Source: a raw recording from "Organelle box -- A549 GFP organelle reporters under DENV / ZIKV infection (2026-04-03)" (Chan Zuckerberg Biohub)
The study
Live A549 human lung adenocarcinoma cells, each well carrying one GFP-tagged organelle marker (LAMP1, NCLN, PNPLA2, RPL36, GOLGA2 or MAP1LC3B), were imaged in 3D on a spinning-disk confocal, either uninfected (two replicate wells) or infected with dengue or Zika virus.

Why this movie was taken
It is one uninfected control field (well B3) of the PNPLA2 set, which has 17 control, 9 dengue and 9 Zika fields; it is a baseline for the infected wells and was not chosen for any event. Left: GFP-tagged PNPLA2, a lipid droplet marker, as the archive's maximum projection, which may not span the cells' whole depth; reduced in size, gamma 0.7, fixed contrast, brightest parts can saturate. Right: label-free phase, one plane, reconstructed from brightfield. Scale 0.352 µm per pixel. Only 4 frames, at 0, 6, 12 and 18 h after the first; cells can move, divide or detach unseen between them. No virus was added to this well; in infected wells, filming began a few hours after virus addition. Bleaching, drift and focus are uncorrected. Fields of one well may overlap and are not independent replicates.

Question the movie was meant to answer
Without virus, how do the PNPLA2 signal and the cells' shape, number and position change, if at all, over 18 h?

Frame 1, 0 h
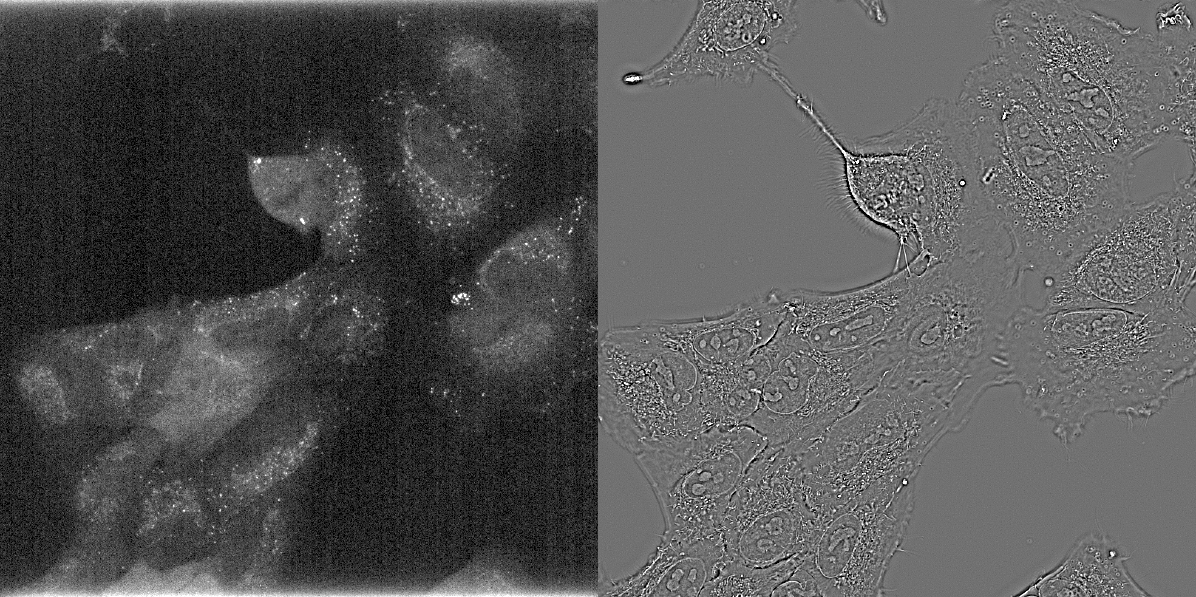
These A549 lung epithelial cells store surplus fatty acids as triglyceride in lipid droplets, and PNPLA2 (ATGL) makes the first cut when that fat is released. From other work, the lipase sits on droplet surfaces, is switched on by ABHD5 and restrained by G0S2, and feeds fatty acids to mitochondria and membrane synthesis. Flaviviruses such as dengue are known to tap these stores, so this uninfected well shows how much the lipase pattern and the cells drift on their own.

The cells now form a subconfluent, spread sheet bordering open substrate, covering roughly two thirds of the field, with intact nuclei and prominent nucleoli. PNPLA2 appears as small puncta, mostly in the cytoplasm around nuclei, over a diffuse haze. The puncta are probably lipase on small droplets, the haze a cytosolic or ER pool plus out-of-focus light; without a lipid dye, neither is proven. Amounts differ between neighbours, so cells are not metabolically or expressively uniform.

One cell at the gap has a thick, concave margin fringed with fine retraction fibres and a long tether to a cell across the gap, suggesting that it recently pulled its edge back under tension. Its body is mostly diffuse, with bright clumps at two corners. The arc of puncta beside it lies in flat cytoplasm around what looks like a second nucleus, so it probably belongs to a flat neighbour that the thick cell partly overlaps. I see no rounded mitotic cell.

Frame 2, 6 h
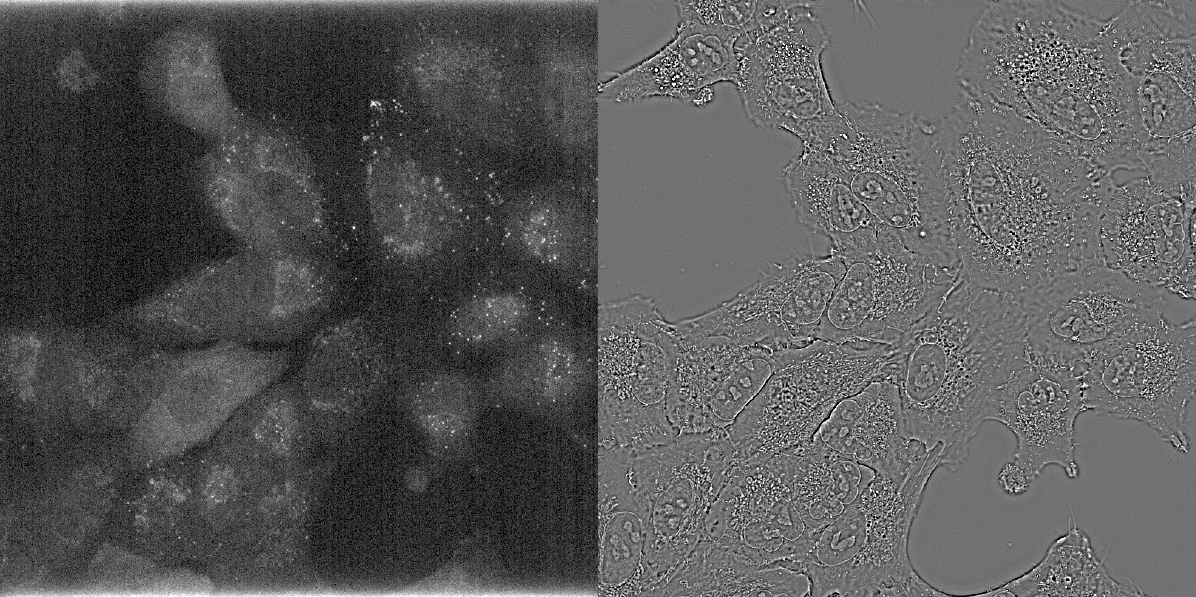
The sheet is crowding and rearranging without virus, as expected of motile, proliferating cells. Cells from across the gap now meet the main sheet, turning the single tether into a continuous cell bridge. The thick, concave cell is no longer recognisable; flat, spread cytoplasm with two adjacent nuclei occupies its place, so its contracted state was probably temporary. Those nuclei are most simply the contracted cell and its flat neighbour, though daughters or a binucleate cell are not excluded. On the far side, several smaller cells stand where two broad ones lay, and visible nuclei have risen overall, from about 20 to 26 by eye. Division and immigration could each contribute, but neither was caught.

Bright PNPLA2 puncta change unevenly. They thin by about a third across the crowded sheet beside the bridge, while the far side as a whole keeps its number. The large cell beside the bridge has fewer than half as many around its nucleus and a tight cluster near its outer edge, while the smaller far-side cells hold puncta close to their nuclei. Droplet transport, fusion or turnover could do this, but focus and bleaching forbid reading it as lipolysis. No cell shows obvious death.

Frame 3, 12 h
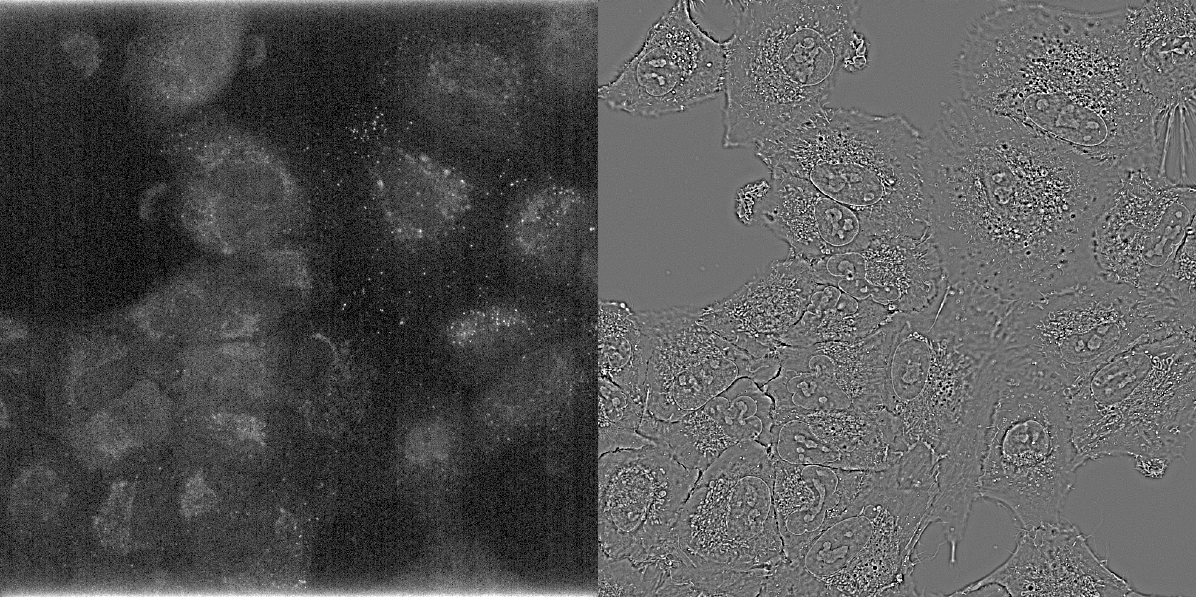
The cells keep rearranging and packing without virus. Below the bridge, broad or elongated cells have given way to smaller polygonal ones with close borders. Division, immigration and compression could each contribute; the nuclei in view hold at about 25, so rearrangement weighs more here than gain in number, and no mitosis was caught. At the lower gap, a cell that had been pulled in on narrow stalks has spread and now meets the cell opposite, splitting the gap. Elsewhere two cells have pulled apart, leaving a fan of straight retraction fibres, so adhesion is being lost as well as made. A border now separates what are probably the bridge's two adjacent nuclei, arguing against a binucleate cell.

PNPLA2 remains punctate in the large, flat cell, where the edge cluster has loosened, spots are scattered through thin cytoplasm, and others still rim the nuclear area. Bright puncta keep thinning across the crowded cells, whose haze has not risen to replace them; the newly spread cell is also mostly diffuse. Droplet turnover is possible, but focus or bleaching could also hide small droplets. One cell shows a curved signal beside its nucleus, perhaps an ER pool. Granular knobs at free margins could be blebs or retracting cytoplasm; their parent cells look intact.

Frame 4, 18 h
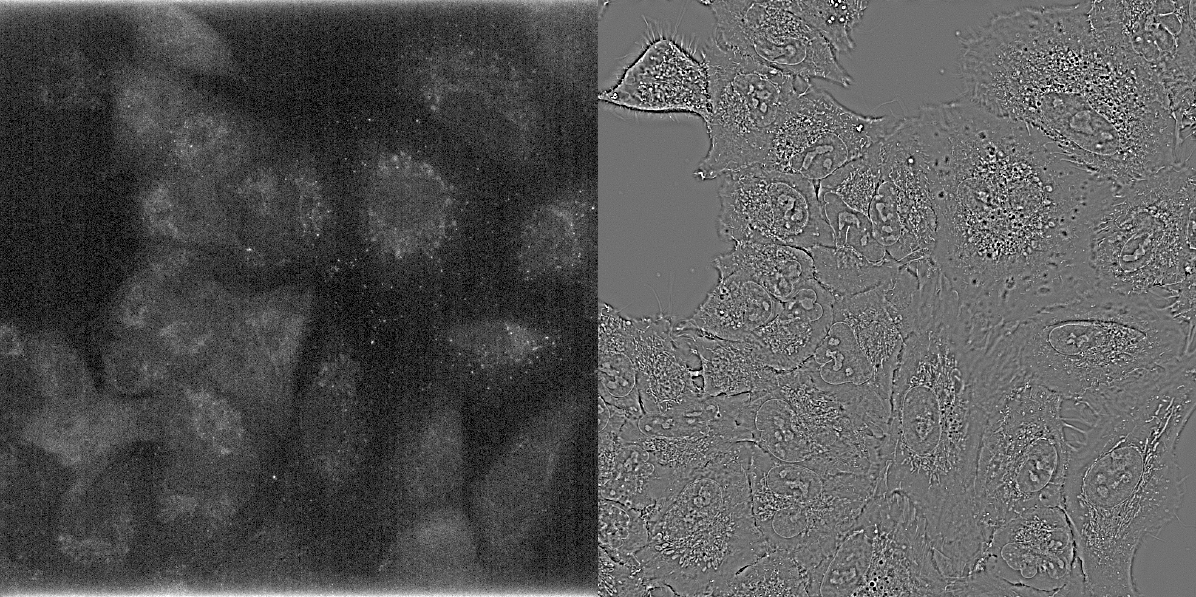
The uninfected sheet keeps filling in while individual edges still contract. The lower gap has closed apart from open substrate at its far side, cytoplasm has spread back over most of the space where two cells had pulled apart, and more, smaller cells with separate nuclei now pack the bridge. About 30 nuclei are in view; division and immigration both remain possible, with no rounded mitotic cell caught. At the upper gap, a cell that was flat at 12 h is thick and triangular, its edges bristling with retraction fibres, so the contracted state seen at 0 h recurs without virus, probably as actomyosin tension outpaces adhesion. This cell's PNPLA2 signal is dim and has not risen with its thickness.

The large flat cell has lost most of its outlying edge cluster, so what remains is mainly a ring around its nuclear area. That ring was partly there at 12 h and has not gained puncta, so the change looks more like loss or dimming of outlying spots than inward transport. Bridge cells show puncta beside nuclei over persistent haze. The curved signal noted at 12 h has given way to granular perinuclear signal, so it was not a lasting structure.

Over 18 h, then, crowding and shape change substantially, and PNPLA2 does show a field-wide trend: bright puncta fall at every step, to about 40% of their first number, while cells cover more substrate. The haze falls less, by about a quarter above background. Droplet consumption could do this, since the lipase disperses into the cytoplasm where droplets are scarce (PMC7316345), but bleaching alone could produce much of it. I see no obvious death.

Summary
A549 cells store fatty acids as triglyceride in lipid droplets, and PNPLA2 begins their release by acting at the droplet surface (known from other work). At 0 h these uninfected cells form an open sheet. GFP-PNPLA2 appears as cytoplasmic puncta, probably lipase on droplets, over a diffuse pool that differs between neighbours. One cell at the gap is contracted, fringed with retraction fibres and tethered to a distant cell. By 6 h cells bridge that gap, flat cytoplasm occupies the contracted cell's place, and smaller cells stand where two broad ones lay. By 12 h the cells below the bridge are smaller and more tightly packed; a newly spread cell divides the lower gap, while another pair has separated, leaving retraction fibres. By 18 h both of those spaces are mostly filled, yet a cell at the upper margin has contracted. Bright PNPLA2 puncta thin out throughout. In a large flat cell they are densest around the nucleus at 0 h, share the cell with an edge cluster at 6 and 12 h, and persist mainly as a perinuclear ring at 18 h, after the outlying spots have gone.

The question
The movie answers this partly. Cell shape and position clearly change without virus: cells cover roughly 65% of the field at 0 h and about 90% at 18 h, and nuclei in view rise from about 20 to 30 by eye. Division and immigration cannot be separated, because no mitosis was caught and six hours pass unseen between frames. PNPLA2 stays punctate with a diffuse background in all four frames, but bright puncta fall at every step, from about 400 to 165 at one fixed threshold, and the diffuse signal falls by about a quarter above background. Three other control fields, in this well and the other, also lose bright puncta (by about 35 to 40%), as do one dengue and one Zika field overall, so fading puncta alone cannot be called a viral effect. Bleaching, focus and cell thickness prevent reading the fall as lipase or droplet loss. No obvious death appears. One field cannot define the control range.

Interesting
First, the large flat cell, apparently the same one throughout, gains prominent dark, round inclusions in phase around its nucleus by 12 and 18 h, and a broad neighbour shows them already at 6 h. PNPLA2 sits preferentially on the bright phase granules in both cells and not on the dark bodies, at every time point. The dark inclusions are therefore more likely vacuoles or lysosomes than PNPLA2-coated droplets; I am fairly sure of the build-up and the mismatch, unsure of identity. Neutral-lipid and lysosomal dyes with GFP would separate them.

Second, this cell stays broad and shows no clear sign of division while neighbours crowd, although granules hide its nucleus by 18 h. It could be polyploid, senescent or simply well spread; confidence is low. DNA content, EdU labelling and senescence markers, with frequent imaging, would test this.

Third, contracted cells with fibre-fringed edges appear at free margins at 0 and 18 h, and similar cells appear in other control fields. This probably reflects actomyosin tension outpacing adhesion, and the first cell's apparent respreading suggests reversibility; confidence is moderate for tension, lower for reversibility, since identity was lost. Imaging every few minutes with an actin reporter, with and without a ROCK inhibitor, would test both, and would show whether such shapes could be mistaken for viral cytopathic effect.

